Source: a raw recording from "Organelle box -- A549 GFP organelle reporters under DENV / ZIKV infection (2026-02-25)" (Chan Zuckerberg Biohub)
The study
Live A549 human lung adenocarcinoma cells, each well carrying one GFP-tagged organelle marker, were imaged in 3D every 6 h on a spinning-disk confocal in four conditions: two uninfected replicate wells, one Dengue-virus well and one Zika-virus well. The collection allows organelle markers to be compared with and without infection.

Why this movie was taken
It is one of 18 uninfected control fields (wells A1 and B1) for this marker; this one is from well B1. No virus was added. Left panel: GFP-tagged EDC4, a P-body marker, as the archive's maximum projection, which may not span the full cell depth; it is reduced in size and shown with gamma 0.7 and fixed contrast, and the brightest parts can saturate. Right panel: label-free phase of the same field, one plane, reconstructed from brightfield. Scale 0.352 µm per pixel. There are only 4 frames, at 0, 6, 12 and 18 h after the first frame, so cells can move, divide or detach unseen in between. No bleaching, drift or focus correction was added. Fields of one well may overlap and are not independent replicates. The field was not chosen for what it shows and may be uneventful.

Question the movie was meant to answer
In uninfected cells, how is the EDC4 signal distributed, and do it, the cells' shape or their number change over 18 h?

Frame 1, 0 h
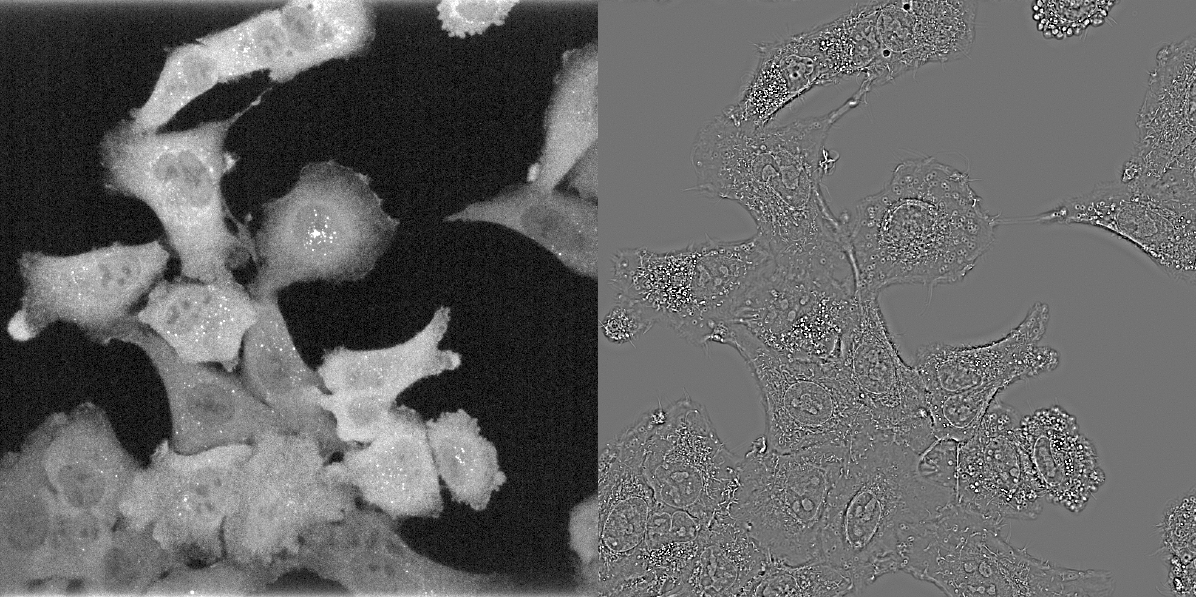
These A549 cells keep EDC4 in two pools. EDC4 is a scaffold that helps join the decapping enzyme DCP2 to its activator DCP1a, so that mRNAs lose their caps and can be degraded. Other work shows that decapping factors and untranslated mRNAs condense into P-bodies, which exchange components with the cytosol and grow or shrink with the supply of non-translating mRNA. Flaviviruses have been reported to disturb P-bodies, so these virus-free cells set the baseline for how much EDC4 condensation, cell shape and number vary over 18 h.

At 0 h, most EDC4 signal is diffuse in the cytoplasm and weaker in the nuclei, with small puncta, presumably P-bodies, scattered in many cells. One broadly spread cell instead gathers large, bright puncta beside and partly over its nucleus. It may hold more non-translating mRNA or have clustered its P-bodies along microtubules, but a projection cannot place them in depth, and one marker cannot exclude other aggregates. Diffuse signal also differs between neighbours, probably through unequal expression or cell thickness.

The culture is subconfluent: many cells are flat and adherent, with broad lamellae or tapered processes beside open substrate, while a few are compact with knobbly, blebbed margins, possibly poorly attached or stressed.

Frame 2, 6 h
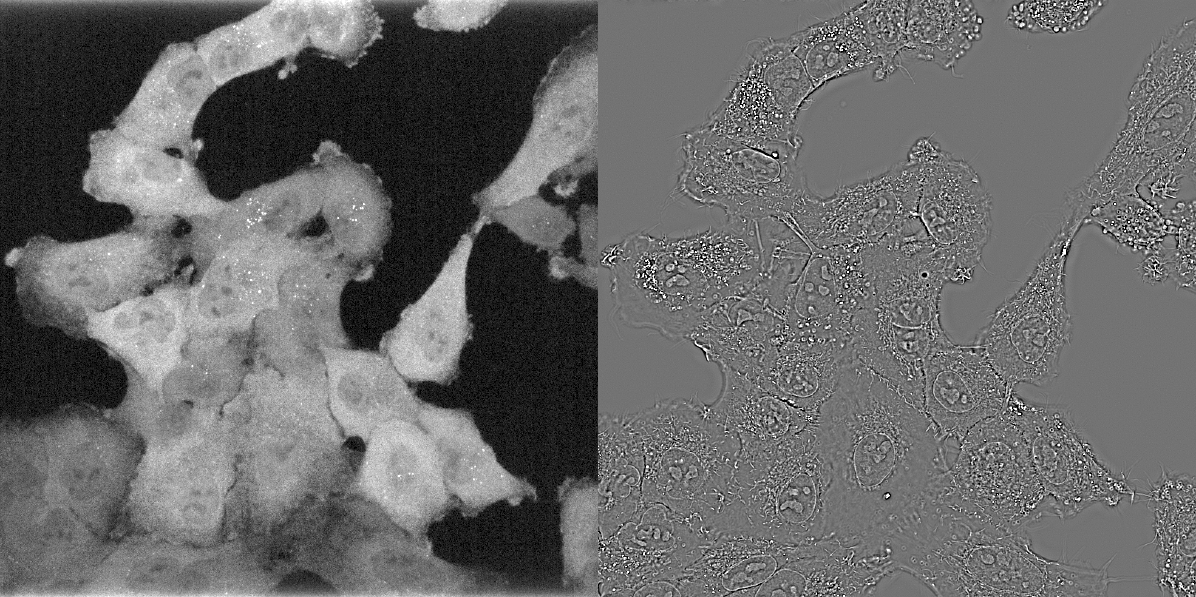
The EDC4 pattern broadly survives while the cells rearrange: signal is still mostly diffuse in the cytoplasm, weaker in nuclei, with scattered puncta. These are somewhat sparser per area of cell than at 0 h, partly because the cells have spread from about 52% to 60% of the field, and the brightest ones remain.

Where the broad cell held its large cluster, two adjoining, similarly dim cells now each carry a smaller group of bright puncta near the nucleus. They are probably its daughters, although division went unseen and a neighbour could have moved in. In other cells P-bodies dissolve at mitosis and re-form in G1, so these groups may have reassembled rather than been split; a 6 h gap cannot tell. If they are sisters, a shared tendency to form large puncta would point to a heritable cell state rather than passing stress.

The central cells now meet along longer borders, having spread and migrated into open substrate. The compact, blebbed cells at the lower right edge appear to have given way to flatter, tapered ones, so their earlier shape was probably temporary rather than a sign of dying. Blebbing has not ended everywhere: a compact cell at the upper margin is still knobbly, and the end cell of the nearby arc has newly become so.

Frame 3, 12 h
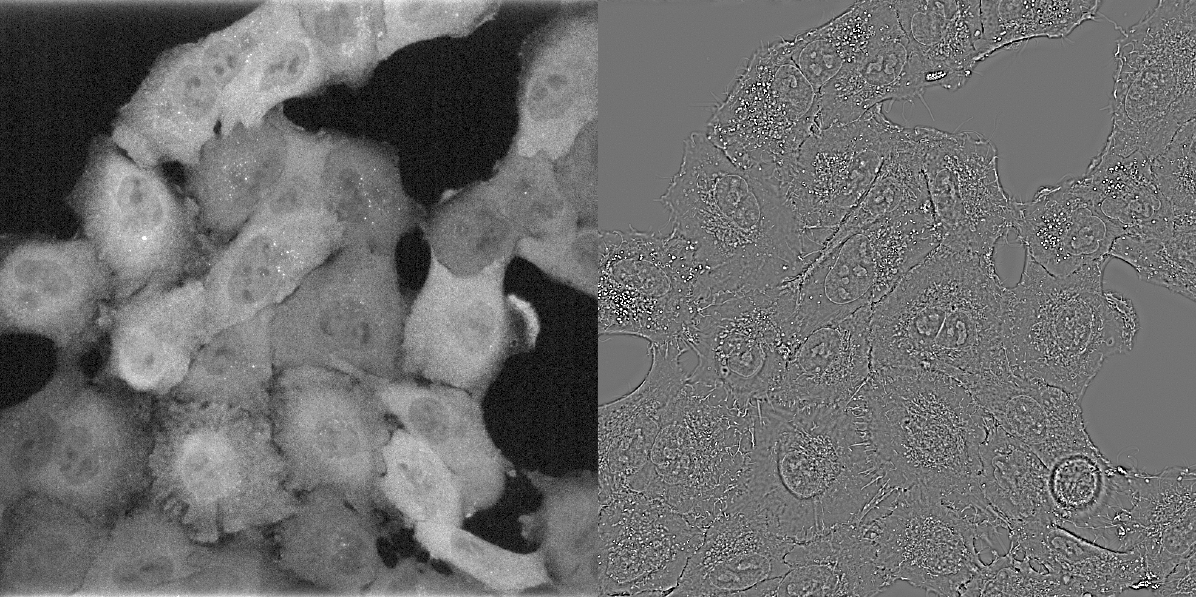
EDC4 condensates have become sparser and fainter across the culture. Detectable puncta fall to about a third of their 6 h number although the cells now cover about three quarters of the field, while the diffuse signal dims by only about an eighth. In the two presumed sister cells, if these are the dim pair now in the upper centre, puncta stay near the nucleus but are fainter than at 6 h. P-bodies probably shrank as mRNAs returned to translation or were degraded, or as more cells entered G1, since related GW bodies are reported to be largest in late S and G2 (PMC4356155). Dimming alone looks too small to explain the fall, but flattening of the cells, bleaching or a change in depth could add to it. This weakens the idea of a fixed heritable state. A neighbouring elongated cell still has a perinuclear cluster.

The cells keep closing open substrate. The tapered cell has broadened and now joins the central group to the cells on its right, and the upper arc, already touching the centre, now borders it broadly, leaving small gaps. Spreading and migration explain much of this; division may contribute.

In phase, one cell at the lower right has rounded up without a matching bright GFP sphere, so it may sit above the projected depth. Fine strands on the substrate beside it, where EDC4 signal is absent, may be retraction fibres, as left by a cell rounding for mitosis, but detachment could also explain it; no chromosomes are resolved.

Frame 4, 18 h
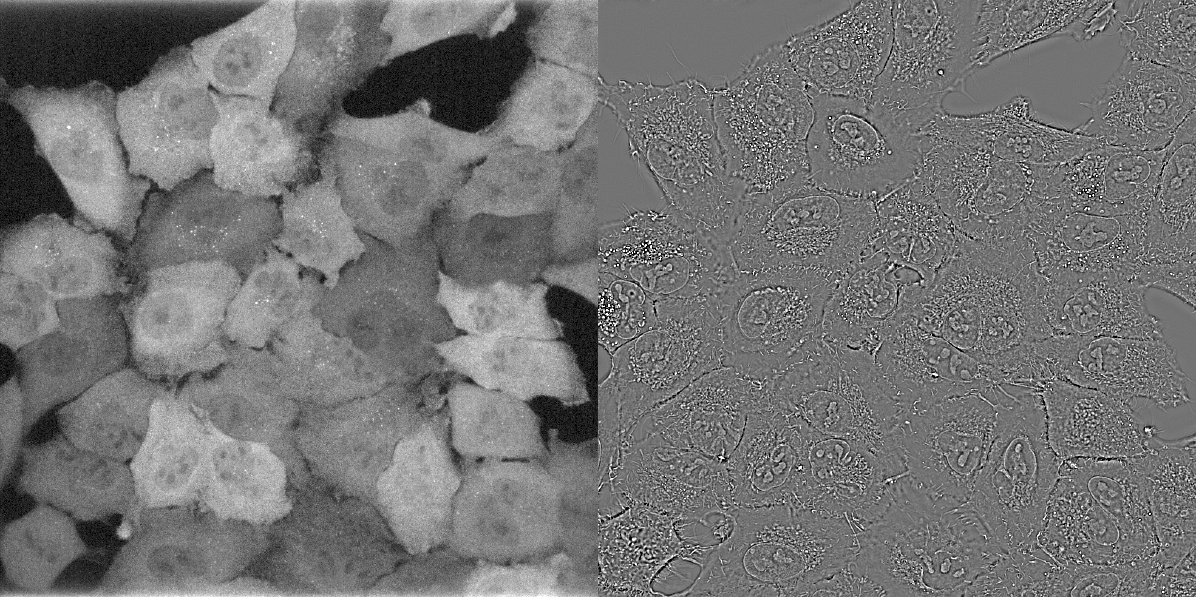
The culture is approaching confluence, with cells over nearly nine tenths of the field, probably through both proliferation and migration. Where one bright cell bordered open substrate on the right, two adjoining cells of matching EDC4 brightness now lie side by side, most likely its daughters, although division went unseen. A second matched bright pair at the lower left lies where one similarly bright cell with a ruffled margin sat at 12 h, and may be another division. The rounded cell at the lower right is gone and flat, attached cells occupy that area, which fits completed mitosis and respreading better than death, without excluding detachment. The gap between the central and right-hand cells has closed, and the upper one has narrowed.

P-bodies remain as sparse as at 12 h, and their patterning stays cell-specific. Where the elongated cell was, two smaller neighbours each carry perinuclear puncta, perhaps again sisters, while most EDC4 remains diffuse. A dim central cell that appears binucleate at 12 and 18 h keeps only sparse, faint puncta.

Thus, across 18 h, uninfected cells spread, rearrange and probably multiply while the puncta they show become fewer and fainter, without vanishing. A viral effect would need to exceed both this decline, whatever its cause, and the cell-to-cell variation.

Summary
EDC4 supports mRNA decapping, bringing DCP2 together with its activator DCP1a. In other work it also concentrates in P-bodies, condensates that exchange components with the cytosol and vary with the supply of non-translating mRNA. In these uninfected A549 cells, most EDC4 stayed diffuse in the cytoplasm from 0 to 18 h and was generally weaker in nuclei, while many cells carried small puncta, presumably P-bodies.

Those puncta became fewer and fainter across the culture, most clearly between 6 and 12 h. At 0 h one broad cell held a large perinuclear cluster; at 6 h two adjoining cells, probably its daughters, each held smaller groups, and the presumed pair's puncta were fainter at 12 h. Some cells kept perinuclear clusters to 18 h.

Meanwhile a subconfluent culture with a few compact, blebbed cells flattened, migrated and joined, nearing confluence by 18 h. A rounded cell at 12 h and two brightness-matched pairs at 18 h suggest proliferation, though no division was caught.

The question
The movie answers this partly. EDC4 is mostly cytoplasmic and diffuse in all four frames, with puncta whose number and size differ between cells. Detectable puncta fell from about 10 per 1000 µm² of cell area at 0 h to 7 at 6 h and under 2 at 12 and 18 h, where the count approaches noise. Three other uninfected fields, from both wells, fell in the same direction, as did one dengue-well field, so the decline is not peculiar to this field and cannot by itself mark infection. Diffuse signal dropped only about 13%, and puncta did not look blurred, so dimming or defocus alone is an unlikely cause; flatter cells, bleaching and lost depth may still contribute.

Cells spread from about 52% of the field to 60, 76 and 88%. Most blebbed cells flattened, but blebbing persisted at the upper margin at 6 h. A count by eye rose from about 25 cells to nearly 40, although division cannot be separated from migration across the borders. Six-hour gaps, incomplete projection and saturation limit tracking and measurement of puncta.

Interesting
1. Large perinuclear puncta appear in one cell at 0 h, then in two probable daughters at 6 h. Sisters may briefly share an mRNA or P-body state, or P-bodies may gather near the microtubule-organising centre; GW/P bodies have been found at the centrosome in other human cells (PMC3179929). Confidence is low to moderate. Imaging every 5–10 min with DCP1a and centrosome markers, then depolymerising microtubules, would test this.

2. Puncta thin out as the culture fills. Cells may have been recovering from plating or handling stress, or more may have been in G1, when related GW bodies are reported to be absent (PMC4356155). Confidence that detectable puncta fell is moderate to high, in any cause low. Full-depth puncta counts per cell volume with a cell-cycle reporter, at several plating densities and with illumination controls, would separate these.

3. A dim central cell appears binucleate at 12 and 18 h, and perhaps already at 6 h, and keeps only sparse puncta. Failed cytokinesis or fusion could produce it; overlapping cells or a deeply cleft nucleus are possible. Confidence in two nuclei is moderate, and in any link to P-bodies low. DNA and membrane labels with lineage tracking would help.

4. Diffuse EDC4 differs strongly between neighbours, yet brighter cells do not consistently have more puncta. Condensation may depend more on mRNA supply or other scaffolds than on EDC4 level. Confidence is low, because thickness affects brightness. Full-depth quantification alongside a translation reporter, with cycloheximide to trap mRNA on ribosomes, would test this.

